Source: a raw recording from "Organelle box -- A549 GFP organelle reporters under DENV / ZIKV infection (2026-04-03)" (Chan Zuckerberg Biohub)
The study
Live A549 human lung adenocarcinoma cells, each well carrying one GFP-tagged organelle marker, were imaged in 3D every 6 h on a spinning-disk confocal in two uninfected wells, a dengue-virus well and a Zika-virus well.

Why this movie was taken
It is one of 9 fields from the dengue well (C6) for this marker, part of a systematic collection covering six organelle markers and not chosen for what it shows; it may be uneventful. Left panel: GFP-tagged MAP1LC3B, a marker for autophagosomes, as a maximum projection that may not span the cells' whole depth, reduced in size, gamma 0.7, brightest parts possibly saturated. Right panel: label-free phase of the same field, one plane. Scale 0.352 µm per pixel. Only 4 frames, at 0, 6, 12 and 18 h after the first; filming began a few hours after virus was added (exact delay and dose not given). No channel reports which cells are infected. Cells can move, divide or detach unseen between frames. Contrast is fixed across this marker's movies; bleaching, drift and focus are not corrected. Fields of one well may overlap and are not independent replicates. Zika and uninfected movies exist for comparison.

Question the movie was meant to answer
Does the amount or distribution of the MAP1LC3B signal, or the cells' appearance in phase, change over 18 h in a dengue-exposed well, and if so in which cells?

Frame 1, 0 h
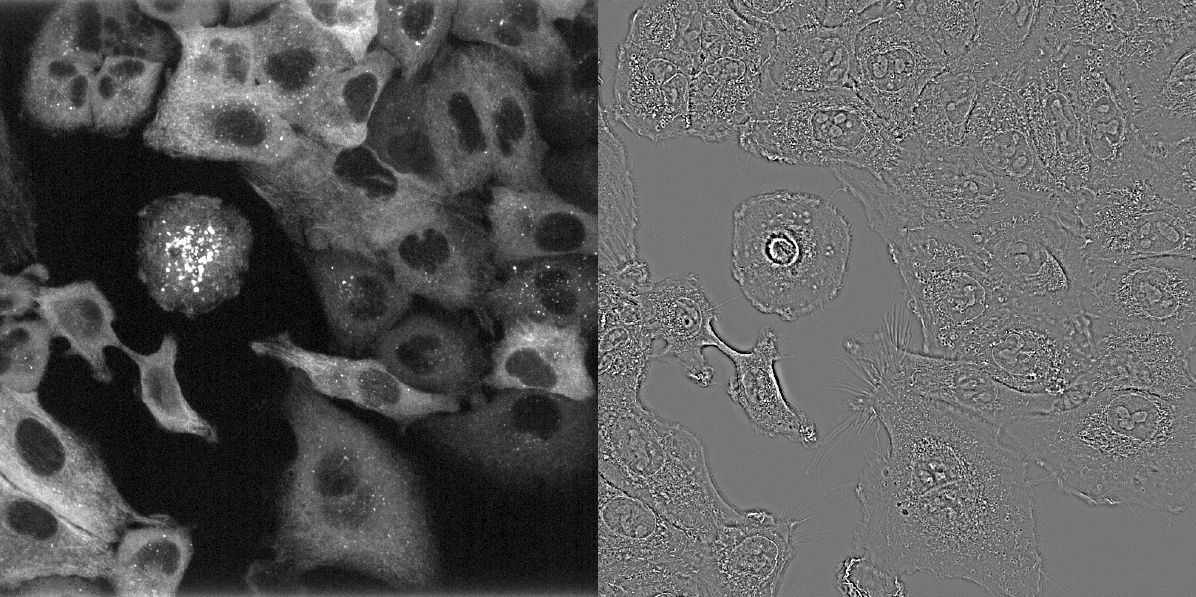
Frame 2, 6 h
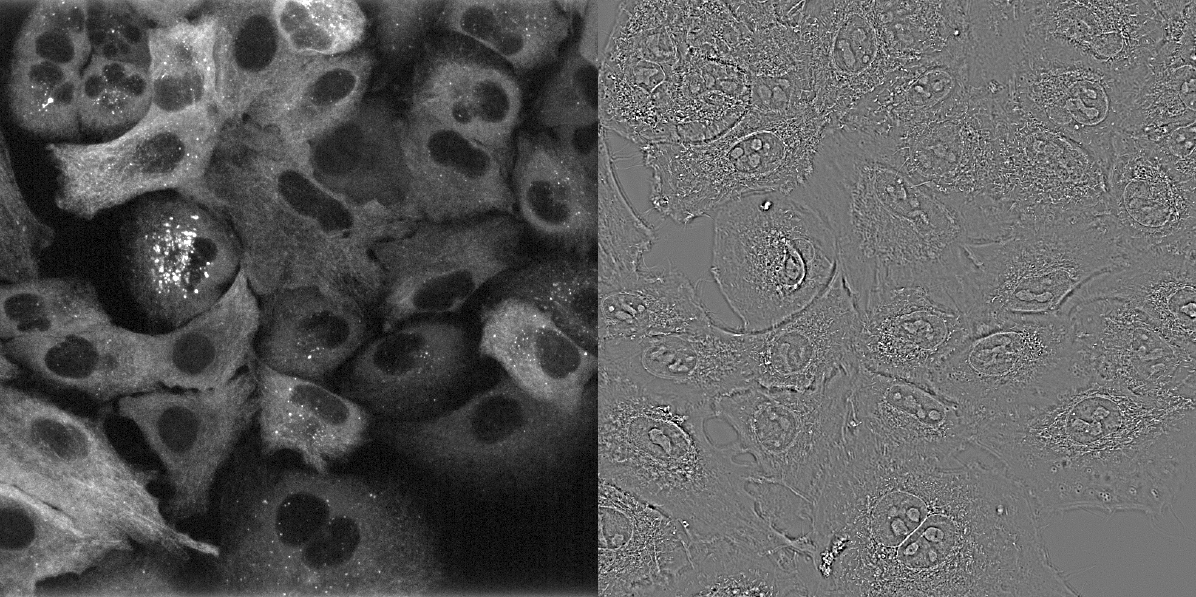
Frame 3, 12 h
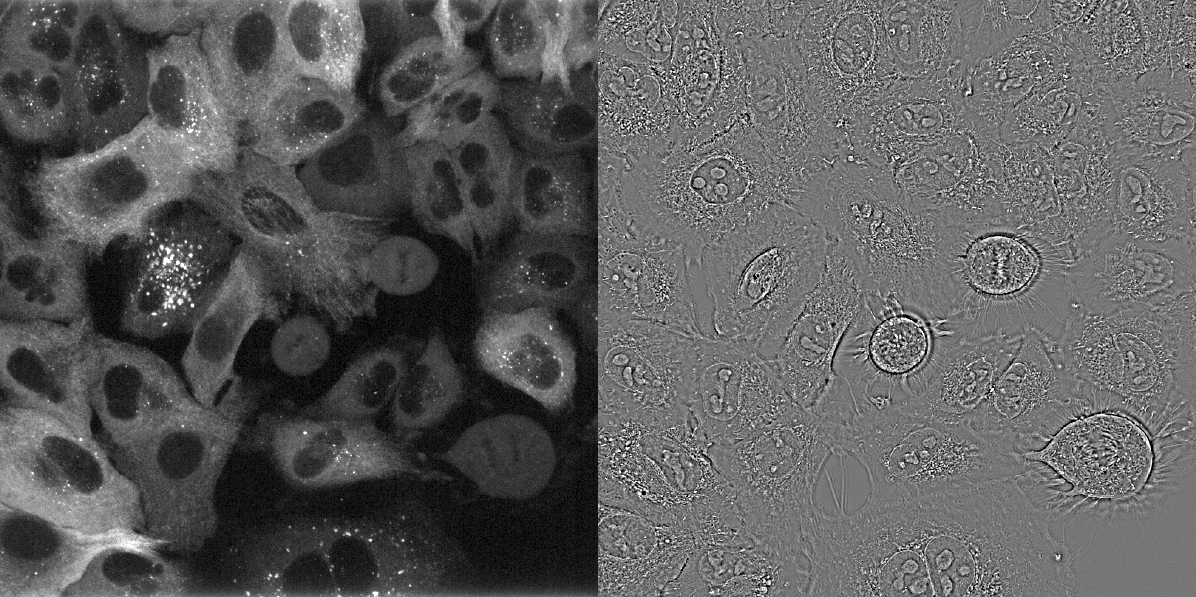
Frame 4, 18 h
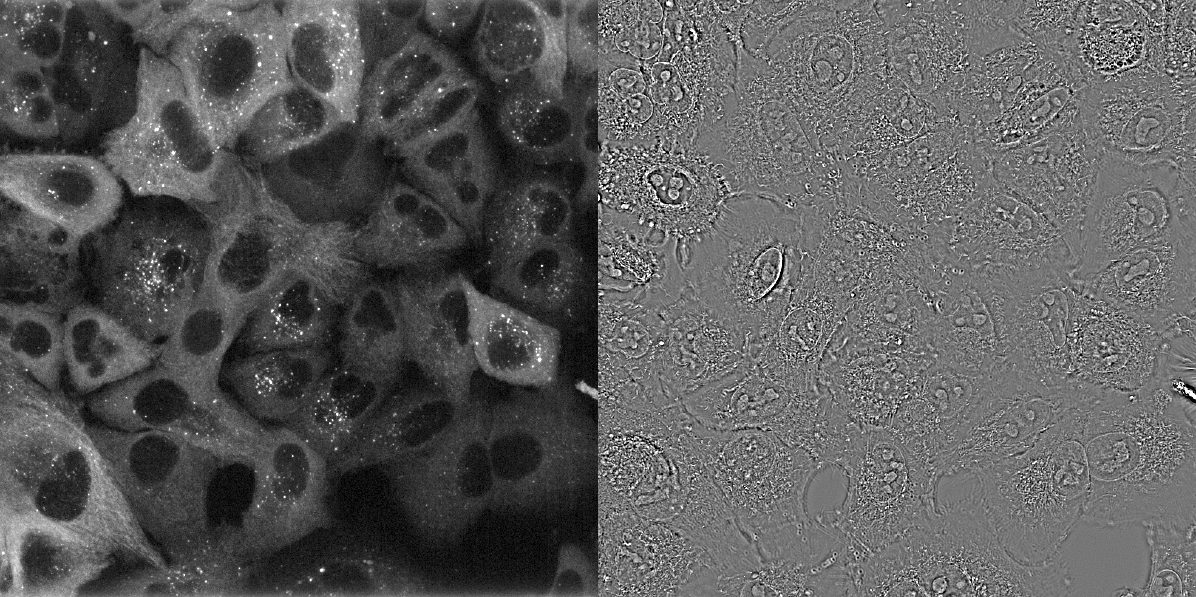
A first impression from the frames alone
Late rise in LC3B puncta occurs in a patch of adjacent cells, not across the whole sheet. Seen: by 18 h several adjacent small cells in the former gap region hold dense clusters beside their nuclei, while cells directly next to them stay diffuse. Inference: a patch could mean sister cells inheriting a shared state, a local condition such as late crowding, or a local group of infected cells. The notes report a larger relative puncta rise in dengue than in uninfected fields, but all the dengue fields share one well.

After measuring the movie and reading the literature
Three touching cells fill with autophagy spots late
In one dengue-exposed field, 3 of 43 cells, touching each other and probably just divided, are dense with autophagy-marker spots at 18 hours while four close neighbours are not, but such a small cluster could be chance in this field, and its cause (virus, ancestry or neither) was not tested.

Not testable here: which cells are infected, and true parentage; neither antigen nor short-interval frames exist. The test of a patch beyond chance could be run, and in this field it is borderline to negative.

What is seen is small. At 18 h, 3 of 43 cells are dense with LC3 puncta (24-30 pixels per 1000; 17-26 spots each) and touch one another; a fourth is middling, and four of four listed close neighbours have 2-5 spots at similar GFP brightness. LC3 puncta do not tell faster autophagy from blocked clearance.

A scan with a window chosen afterwards finds the patch (p 0.011-0.048). Corrected for window size it gives p 0.049 under one measure and 0.065-0.22 under four. Moran's I (p 0.43) and a join count (p 0.16) find nothing, though Moran detects only 30% of planted four-cell patches. The reader's contrast with a quiet sheet is unresolved: other cells rise from a median of 2.0 to 5.6 (p 0.025), more firmly at a strict threshold, but not at an absolute one (p 0.58) and not significantly after blurring frame 4 to match frame 1 (p 0.08).

The dense cells lie where a mitotic cell and a small pair lay at 12 h, and two punctate cells at 6 h. Kinship is my leading reading, but only one of two presumed patch families is dense in both daughters, and the pairing test fails (p 0.07-0.09). Mitosis is known to repress autophagy initiation.

In other movies, clustering is clear in two of two dengue fields and one of one Zika field, and absent from two uninfected fields on four of five measures; one uninfected field is clustered on the fifth and by Moran's I. Dense cells number 5/43, 20/40 and 15/38 in dengue, 2/42 and 0/42 in uninfected, 2/31 in Zika. All dengue fields share one well, and DENV_6 has a rich colony from the first frame, so virus cannot be blamed.

Could processing produce it? The maximum projection may stack puncta in thick, small, recently divided cells, raising density per area, or may miss depth. Similar small diffuse cells in the same frame argue against this for the three cells, but cell thickness was not measured. Gamma was inverted; clipping cannot create spots. For the general rise, sharper late frames (0.154 to 0.194) could contribute.

Nearest known work is sister resemblance, including shared vacuoles, in A549 cells. What remains new is an unproven LC3 example. Score low.

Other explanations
1) Chance adjacency of a few high cells, about 30%. For: corrected scan p 0.049-0.22, Moran null. Against: Moran finds only 30% of planted 4-cell patches.
2) Local infection, about 15% (can coexist with kinship). For: field puncta fraction rises in 3 of 3 dengue fields (4.5 to 7.8, 10.5 to 23.4, 4.7 to 13.4) vs uninfected 3.3 to 4.2, 5.7 to 6.0 and Zika 5.1 to 5.3. Against: one dengue well, no antigen; Zika also rises with a strict threshold (0.94 to 1.57); sharpness also rises most in dengue fields (0.154-0.194, 0.178-0.266, 0.161-0.217), though puncta themselves raise that measure; DENV_6 has a rich colony at first frame (23.6 vs 7.4).
3) Stable clonal basal difference without virus, about 10%. For: that DENV_6 colony. Against here: mothers only mildly punctate.
4) Crowding or post-mitotic recovery alone, about 5%. Mitosis represses autophagy initiation, but two other divisions seem to give diffuse daughters.
5) Artefact, under 5% for the three dense cells; larger for the sheet-wide rise (see full report).

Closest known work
Nearest: PMC6039982 (opened): in tracked A549 cells, sisters share vacuoles inherited from the mother and tend to die alike. Same: cell line, sister resemblance. Differs: toxin, label-free, no LC3 or virus. What is left as new is only an unproven example with an LC3 marker in a dengue-exposed well.
PMC7138195 (opened): autophagy initiation repressed in mitosis and restored afterwards; cautions against LC3 puncta as a mitotic readout. No sister comparison.
PMC3848819 (opened in part): dengue raises LC3 puncta in mouse brain. No adjacency or lineage.
PMC10611120 (opened in part): GFP-LC3 puncta with dengue E staining; passages read give no spatial analysis.
PMC4488468 (abstract only): dengue foci in mosquito cells.

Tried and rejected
Automatic nucleus detection missed nuclei and marked gaps; nuclei placed by hand. The absolute threshold follows diffuse brightness in main (rho 0.42-0.73), so local contrast was preferred; its contrary results are still reported. Moran's I alone: underpowered. Fixed-window scan: window chosen after the fact, replaced by the corrected scan. Inverted-sign control is not zero (0.1-7.4). Not run: antigen staining and short-interval tracking (no such data); uncounted dataset fields beyond the five allowed. Folders of unopened movies were not used.

